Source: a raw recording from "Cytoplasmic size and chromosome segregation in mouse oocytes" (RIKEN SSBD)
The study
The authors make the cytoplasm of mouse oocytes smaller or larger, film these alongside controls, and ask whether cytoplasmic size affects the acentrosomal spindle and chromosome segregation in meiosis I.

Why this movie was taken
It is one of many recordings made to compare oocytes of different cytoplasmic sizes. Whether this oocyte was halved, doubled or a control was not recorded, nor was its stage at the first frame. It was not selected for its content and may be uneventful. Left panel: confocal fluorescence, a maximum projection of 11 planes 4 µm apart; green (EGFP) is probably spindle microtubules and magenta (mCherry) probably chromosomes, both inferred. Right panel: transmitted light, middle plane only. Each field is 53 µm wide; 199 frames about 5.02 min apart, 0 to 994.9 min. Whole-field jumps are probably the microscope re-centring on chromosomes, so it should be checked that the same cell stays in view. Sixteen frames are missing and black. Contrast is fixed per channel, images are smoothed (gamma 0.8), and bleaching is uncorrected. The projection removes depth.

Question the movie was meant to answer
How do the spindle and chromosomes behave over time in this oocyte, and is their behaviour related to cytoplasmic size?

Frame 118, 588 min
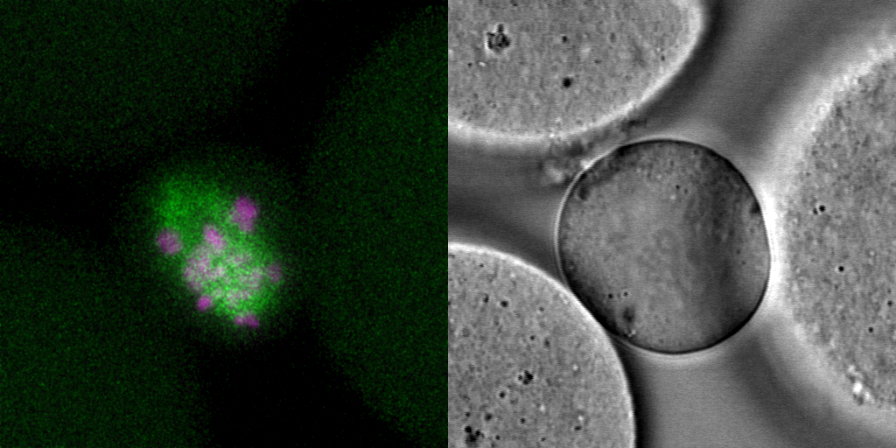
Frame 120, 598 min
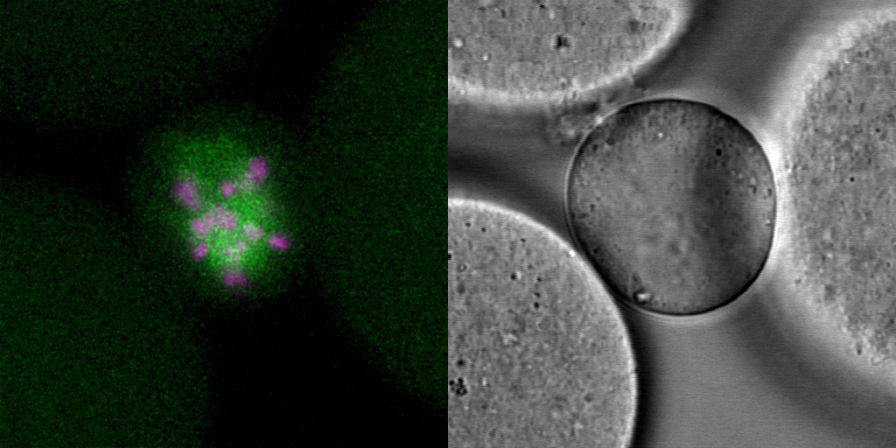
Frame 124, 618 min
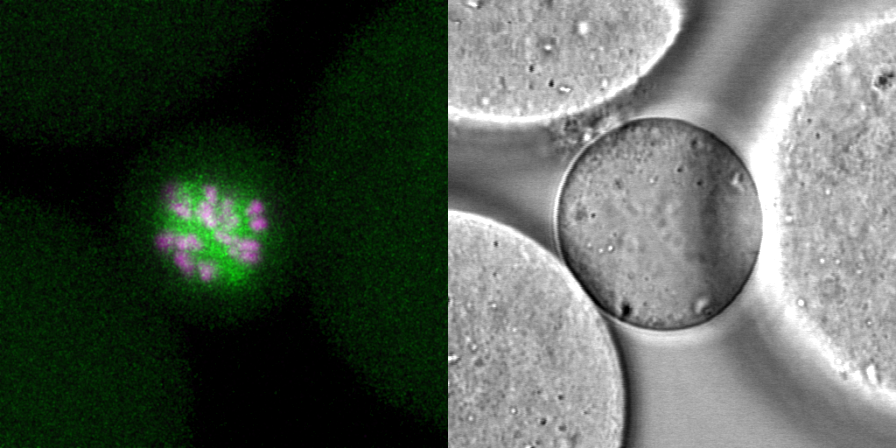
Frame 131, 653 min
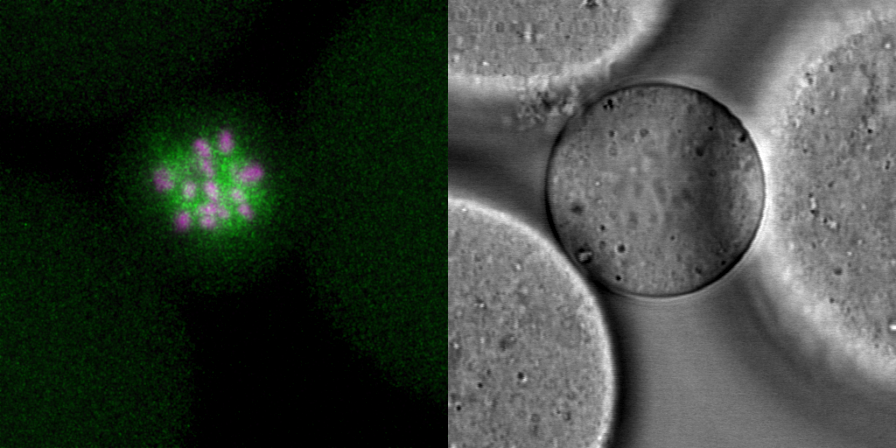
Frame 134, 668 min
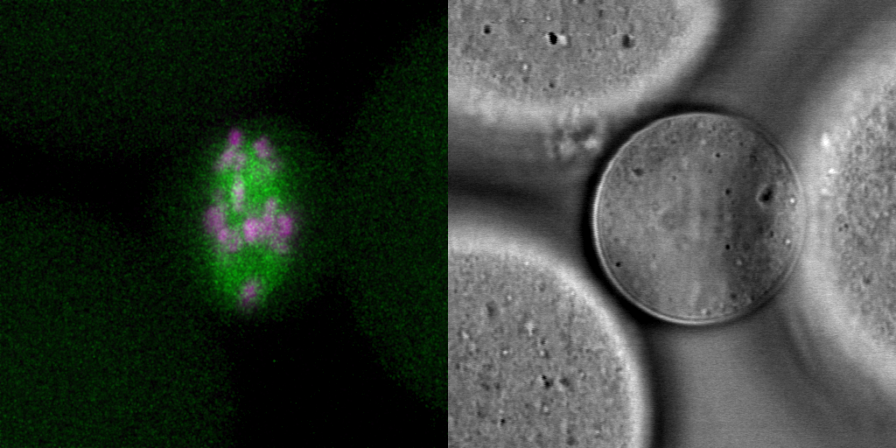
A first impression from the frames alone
Two sister meiosis II spindles reach similar length despite roughly tenfold different cytoplasmic volume. Seen: the oocyte's second spindle reaches about 20-22 µm at 558-578 min. The polar body's reaches about 18-21 µm from 583 min on, filling most of a 25 µm cell. Each inherits one anaphase set and starts within about 10 min of the other. Inference: from the diameters (about 25 and 57 µm) the volumes differ by roughly tenfold, so the pair is an unplanned size experiment within one cell lineage. Spindle length would then scale very weakly with cytoplasm, or the polar body's spindle is limited by the cortex and the oocyte's by something else, such as chromatin. Misalignment in so small a volume could test whether size alone sets alignment quality.

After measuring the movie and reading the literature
Tiny polar body builds a near-oocyte-length spindle
In two of four filmed mouse oocytes the small discarded cell (the polar body) held a second spindle about 19-21 µm long, close to oocyte length although that cell is 10-14 times smaller, but only one of these pairs allowed both settled spindles to be compared, never at the same moment, so why the lengths are close is untested.

What cannot be tested comes first. The comparison needs 3D lengths of both settled sister spindles at one time. The recording is a maximum projection and, in the main movie, the oocyte's spindle leaves view while still growing.

A mouse oocyte 54 µm across divides very unequally, leaving a 24 µm polar body, about a tenfold difference in volume. Each cell inherits one chromosome set and both begin a second spindle within a frame or two. The first reader saw similar lengths and inferred weak scaling with cytoplasm.

In shared frames the main-movie sisters do not match: the oocyte's spindle is 19-21 µm and the polar body's a 12-13 µm mass. Only from about frame 134 does the polar body hold a bipolar spindle, 18.8-19.2 µm in side-on frames, for about five hours. Similar length here compares different stages.

One other oocyte, L16, supplies the missing half. After a 24.4 µm overshoot, its oocyte spindle settles at 18.2 µm (side-on range 16.9-19.4), and its polar body, about 14-fold smaller, holds 21.0 falling to 19.2 µm. The polar body is thus 5-15% longer than the early settled oocyte spindle. Later oocyte frames are shorter (16 µm), largely through tilt, which widens the gap to 20-30%. L22's polar body is irregular and short (median 13.4 µm) before leaving view, and L24's fades. The count is two of four settled polar body spindles and one of four usable pairs.

Length is not the whole spindle. In L16 the polar body spindle is narrower, 8.6 against 11.3 µm, about 0.6 of the volume by an ellipsoid estimate. My earlier idea that inherited, concentrated material compensates is weak: the polar body spindle is brighter in main and L16 but dimmer at first in L22, and cytoplasmic patches disagree. The spindle spans about four fifths of the main polar body, and L16's bends as it shortens, which suggests confinement there; main's stays straight.

Projection could produce part of the result by shortening tilted spindles, especially the oocyte's. It could not easily create a steady 19-21 µm polar body spindle, because projection does not lengthen. Thresholding does not explain it.

The nearest paper I opened, PMC4728387, already argues that ooplasmic components and not volume set meiotic spindle size; PMC4757572 finds small length changes in fused mouse blastomeres but concludes that size matters. What remains is a live sister comparison in one settled pair. The source abstract does not mention it; the full paper was not available.

Verdict: partly confirmed. Length similarity is seen; chromatin, inheritance or cortex as its cause is untested.

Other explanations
1. Cortex-limited polar body spindle that matches by coincidence (about 25%). For: about 79% of cell diameter; in L16 the spindle shortens 21.0 to 19.2 µm while its centreline bend rises from 0.15 to 0.74 µm (maximum 1.02). Against: in the main movie it stays straight (bend 0.09-0.18 µm in frames 151-199).
2. Projection and timing (about 20%). For: the main-movie match sets a growing oocyte spindle against a polar body spindle about 90 min later; maximum projection shortens tilted spindles; L16's sisters settle at different times. Against as a full account: selecting side-on frames in L16 still gives 16.9-19.4 (oocyte) and 20.1-21.2 µm (polar body).
3. Enriched, inherited spindle material compensates for small volume (about 10%). For: polar body spindle brighter in shared frames, ratio 1.17-1.83 (main) and 1.57-1.82 (L16). Against: L22 ratio is 0.77-0.85 in frames 135-138, then 1.11-1.29, so it follows depth or focus; hand-placed cytoplasm patches give 0.082-0.095 vs 0.079 in L16 (little excess) and 0.081 vs 0.044 in main; late main rim 0.054-0.059 lies within neighbouring oocytes' 0.049-0.087; summed signal is equal at main frame 116 (34 vs 35). My first report leaned on this too much.
4. Wrong cell or recentring: rejected, the bridge joins the pair and both stay visible.

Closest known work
Nearest: PMC4728387 (opened). Mouse-pig germinal vesicle exchange; concludes that ooplasmic components and not volume set meiotic spindle size (mouse MI 36, MII 30.5 µm, fixed). Same: weak volume dependence of oocyte spindle size. Differs: across species, fixed, no sister polar body; its MII spindles are longer than the 18-21 µm half-maximum lengths here.
PMC4757572 (opened). Live 2-cell mouse blastomeres: 32.4 µm intact, 35.3 with two fused (not significant), 34.7 vs 40.7 with three fused. Same: small length change with volume. Differs: mitosis, enlarged cells; it concludes that cell size does matter.
PMC12800424 (opened in passages). DNA-to-cytoplasm ratio in mouse embryos; no polar body spindle length in the passages read.
PMC7253481 (opened in passages). Same laboratory, acentrosomal spindle; no polar body passage.
Left as new: only the live sister comparison, one settled pair.

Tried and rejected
Main movie as a same-time comparison: rejected, 19-21 vs 12-13 µm in shared frames. L16 frames 172-179 as a same-time pair: rejected, oocyte spindle near end-on. Tubulin enrichment as main cause: downgraded, L22 goes the other way early. Threshold artefact: not supported. Summed green as tubulin mass: not trusted (projection, gamma, depth, unnamed marker). Poor circle fits of the main oocyte after recentring (34-49 µm): discarded for frame 1. Side-on plate test: works where chromosomes form a plate, weak in L16's polar body, whose polar chromosomes broaden the axial spread. Size and alignment quality: not tested; both long-followed polar bodies keep chromosomes near the poles, with age and confinement confounded. Corrected from the first version: that length agrees 'within about 10%', and that the main polar body rim is free of green.

